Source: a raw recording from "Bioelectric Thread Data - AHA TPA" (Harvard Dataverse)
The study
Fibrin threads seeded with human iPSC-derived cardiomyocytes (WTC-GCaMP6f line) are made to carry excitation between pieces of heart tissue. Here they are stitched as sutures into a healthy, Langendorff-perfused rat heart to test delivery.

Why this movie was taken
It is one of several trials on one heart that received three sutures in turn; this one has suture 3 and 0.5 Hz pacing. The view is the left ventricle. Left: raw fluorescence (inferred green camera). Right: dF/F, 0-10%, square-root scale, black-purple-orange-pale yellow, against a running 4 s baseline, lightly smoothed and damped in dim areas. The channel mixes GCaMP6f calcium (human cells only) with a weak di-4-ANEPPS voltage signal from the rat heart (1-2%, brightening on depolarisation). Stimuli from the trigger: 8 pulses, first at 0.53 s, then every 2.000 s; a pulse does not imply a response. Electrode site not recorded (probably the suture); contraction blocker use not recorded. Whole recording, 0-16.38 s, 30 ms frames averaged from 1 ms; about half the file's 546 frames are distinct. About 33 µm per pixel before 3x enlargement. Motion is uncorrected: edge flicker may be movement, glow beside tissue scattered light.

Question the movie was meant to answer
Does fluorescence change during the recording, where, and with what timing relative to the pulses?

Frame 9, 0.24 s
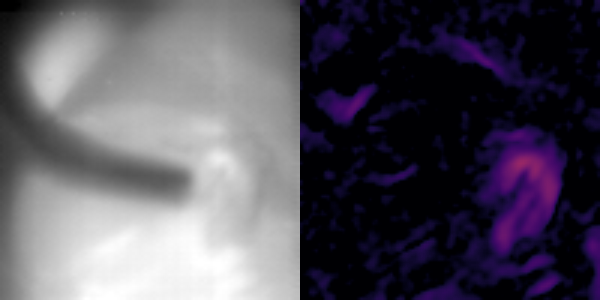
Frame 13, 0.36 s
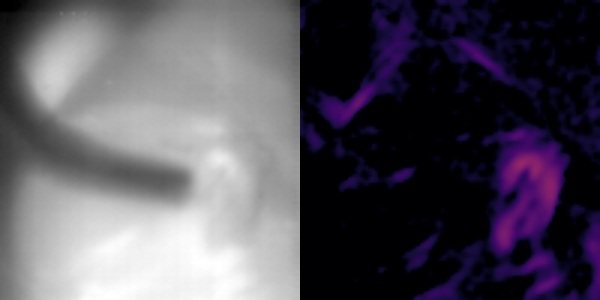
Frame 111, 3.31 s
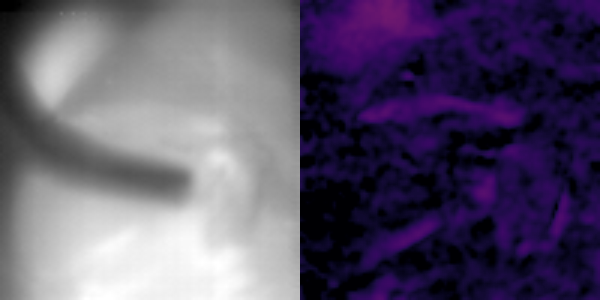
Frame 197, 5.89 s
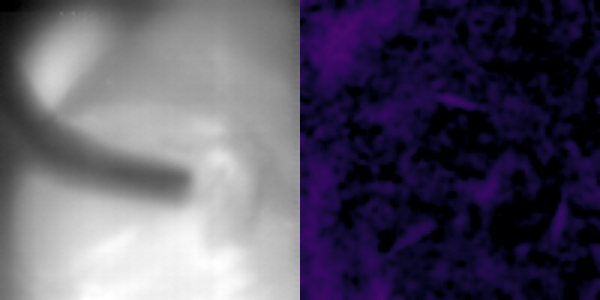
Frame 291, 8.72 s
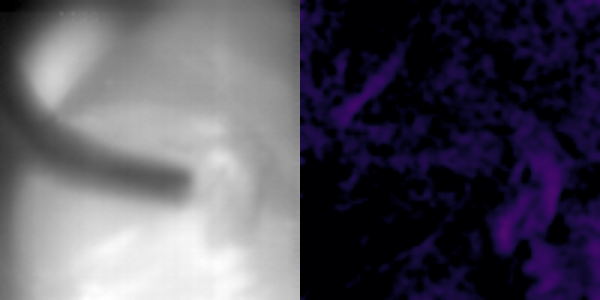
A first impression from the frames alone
Premature paced beats seem to contract weakly and the next beat strongly (possible mechanical restitution and post-extrasystolic potentiation). At 4.66 s, 0.12 s after the paced beat of 4.54 s, the whole view is almost flat. At 5.11 s, the same delay after the next beat (4.99 s, following the 0.45 s pause), the fold is deeply dark while its edge streaks and the lobe are bright, the pattern linked to contraction in earlier notes. After the fifth pulse, at 8.72 s, the fold is bright and the lower muscle dark, which resembles filling rather than contraction. It is established that a premature beat finds the calcium release machinery incompletely recovered and contracts weakly, while the beat after the pause is potentiated. If so, the fold's odd brightening at 8.66-8.72 s may be a beat that excited the muscle but barely moved it. It would also mean that contraction was not fully blocked. The clearest comparison is one pair, and the slow whole-tissue shift could alter the edge signals.

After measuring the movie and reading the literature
Early paced beats barely move the rat heart
In one recording, seven of eight electrically triggered early heartbeats fired a near-normal electrical signal but were followed by little or no contraction-like movement, which is known behaviour, while the seemingly extra-strong next beat could not be separated from slow background motion of the preparation.

Limits first. Rat calcium, pressure and filling were not recorded, so cause cannot be tested. None of the four other movies opened had captured premature beats. Pulses every 2 s are nearly locked to a background motion of about 8 s, so eight pulses give about four independent situations.

A ventricle beating at about 3 Hz was stimulated every 2 s. Seven pulses gave an extra upstroke 0.14-0.21 s after a sinus beat, followed by a constant 0.45 s interval, so the muscle was captured; pulse 2 fused with a sinus beat. The first reader's flat view at 4.66 s and dark fold at 5.11 s are in the pixels.

Movement was measured by rigid optical flow as relaxation after mid-systole, avoiding upstroke frames. Paced beats average -0.011 pixel, next beats 0.116; paced is lower in 8 of 8, or 7 of 7 without the fused pulse. Paced beats are also below 31 other full beats (p=0.007). Their upstroke is as large as two beats later. The same comb on background motion of four other movies never combined this mean difference with uniform sign, although the mean alone was reached at 10-12% of offsets in two movies. Contrary results: pulse 7 moved; the range measure gives 7 of 8; an earlier baseline-corrected measure gave p=0.055 and no difference from preceding sinus beats; fourth beats after pacing are equally low. The likely reading is excitation with little movement, at least in this view. Beat-locked motion also indicates contraction was not fully blocked.

Potentiation is not shown. The next beat exceeds the one after it in only 5 of 8 (p=0.84). Its size varies fivefold, and pulses 1-4 are matched by 5-8 (r=0.99, four pairs), though other beat classes do not recur this well. Background motion recurs near 8 s as a peak in all five movies but passes strict surrogates in two. Movie 020, without capture at the pulses, has a similar rise and fall across six beats. So the pair at 4.66/5.11 s was the most favourable of eight. The fold brightening near 8.72 s may be slow drift.

Could processing produce this? The display's running baseline and smoothing could shape the flat and dark appearances; the motion measure uses short raw differences, but 30 ms averaging and sub-pixel size limit it, and averaging over pulses cannot remove motion locked to pacing.

In rat papillary muscle, a stimulus at 0.2 s gave no contraction and the next rose 39% (PMC4710906); PMC6098862 agrees on potentiation. The record does not mention it; no source paper was found. A probable, ordinary case.

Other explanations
A. True potentiation decaying over beats (0.116, 0.114, 0.054, -0.010). For: order, and rat literature at these intervals. Against: R1>R2 in 5 of 8 only; movie 020, in which pulses did not capture, has a similar six-beat profile (0.124, 0.167, 0.188, 0.127, 0.023, 0.039). About 40% that some is present.
B. Background, non-cardiac motion produces the whole paced/next difference. For: only 39% of lower-muscle motion variance is beat-locked in unpaced 018, 59% in main; 1.23 Hz in all five movies; 020 and 021 each have a sham six-beat comb with 8/8 same sign (means 0.104 and 0.067); background mean alone reaches 0.127 in 018 and 020. Against: never with uniform sign as well. About 20%. The source (pump, suspension) is not identified. Failing to see R3, R4 and paced values recur at 8 s weakens the background account of those beats.
C. A paced wave from another site changes local direction of motion, not strength. Upstroke maps correlate only 0.25 (includes fused pulse and motion). One view, no strain. About 15% as main cause.
D. Extra filling in the 0.45 s pause, or absence of the atrial beat after a paced beat. Not separable; later windows leave the paced mean near zero (-0.019 to -0.005).
E. No capture: rejected, 0.45 s reset in 7 of 7 unfused pulses.
F. Display scaling or running baseline: rejected for the motion measure, which uses short-window raw differences.

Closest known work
Nearest: PMC4710906 (opened). Rat papillary muscle, 36 C: in intact rats an extra stimulus at 0.2 s caused no extrasystolic contraction and the next was 39% larger. Same species and coupling; differs in isolated isometric force, 0.5 Hz base rate, no imaging. Left as new here: only the optical sub-pixel readout in a whole heart, in one movie.
PMC6098862 (passages opened): rat papillary muscle; extrasystolic contraction grew from 0.225 to 0.5 s, next beat potentiated after 0.2-0.25 s but not 0.5 s. Same differences.
PMC13526725 (passages opened): model calibrated on canine data; shorter coupling weakens the premature beat and strengthens the next.
PMC7264405 (opened): optical tracking in contracting rabbit hearts; above 8 Hz every stimulus excites but only every second moves the heart fully. Differs in species and steady rapid pacing.
PMC10952556 (searched for pump and vibration terms): no match.

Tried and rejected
Motion-pattern projection with diastolic baseline: baseline wandered; class differences noisy. Baseline-corrected amplitude: P<R1 only p=0.055 and large negative values in unpaced 018, so the baseline-free measure was chosen afterwards, which makes its p values optimistic. A check failed at plotting; a check was empty. Exact-harmonic background model not fitted, since 8.0 s is four pacing periods. Templates across movies agreed only moderately (r 0.44-0.71 with slow shift, 0.25-0.53 without), so none was subtracted. The 8 s recurrence: against independent-half surrogates main, 020, 021 pass, 018 (p=0.48) and 023 (p=0.40) fail; against phase-random surrogates only 020 and 021 pass (main p=0.17). Per-beat 8 s repeat: r=0.51 in main (19 pairs) and 0.54 in 020 (16), but 0.54 with p=0.14 in 023 (9), -0.29 in 021 (23), none available in 018. The spontaneous early beat at 2.14 s had 0.022, also small, but lies in the slow shift and the next is fused. Search for pump-motion precedents: no direct match.

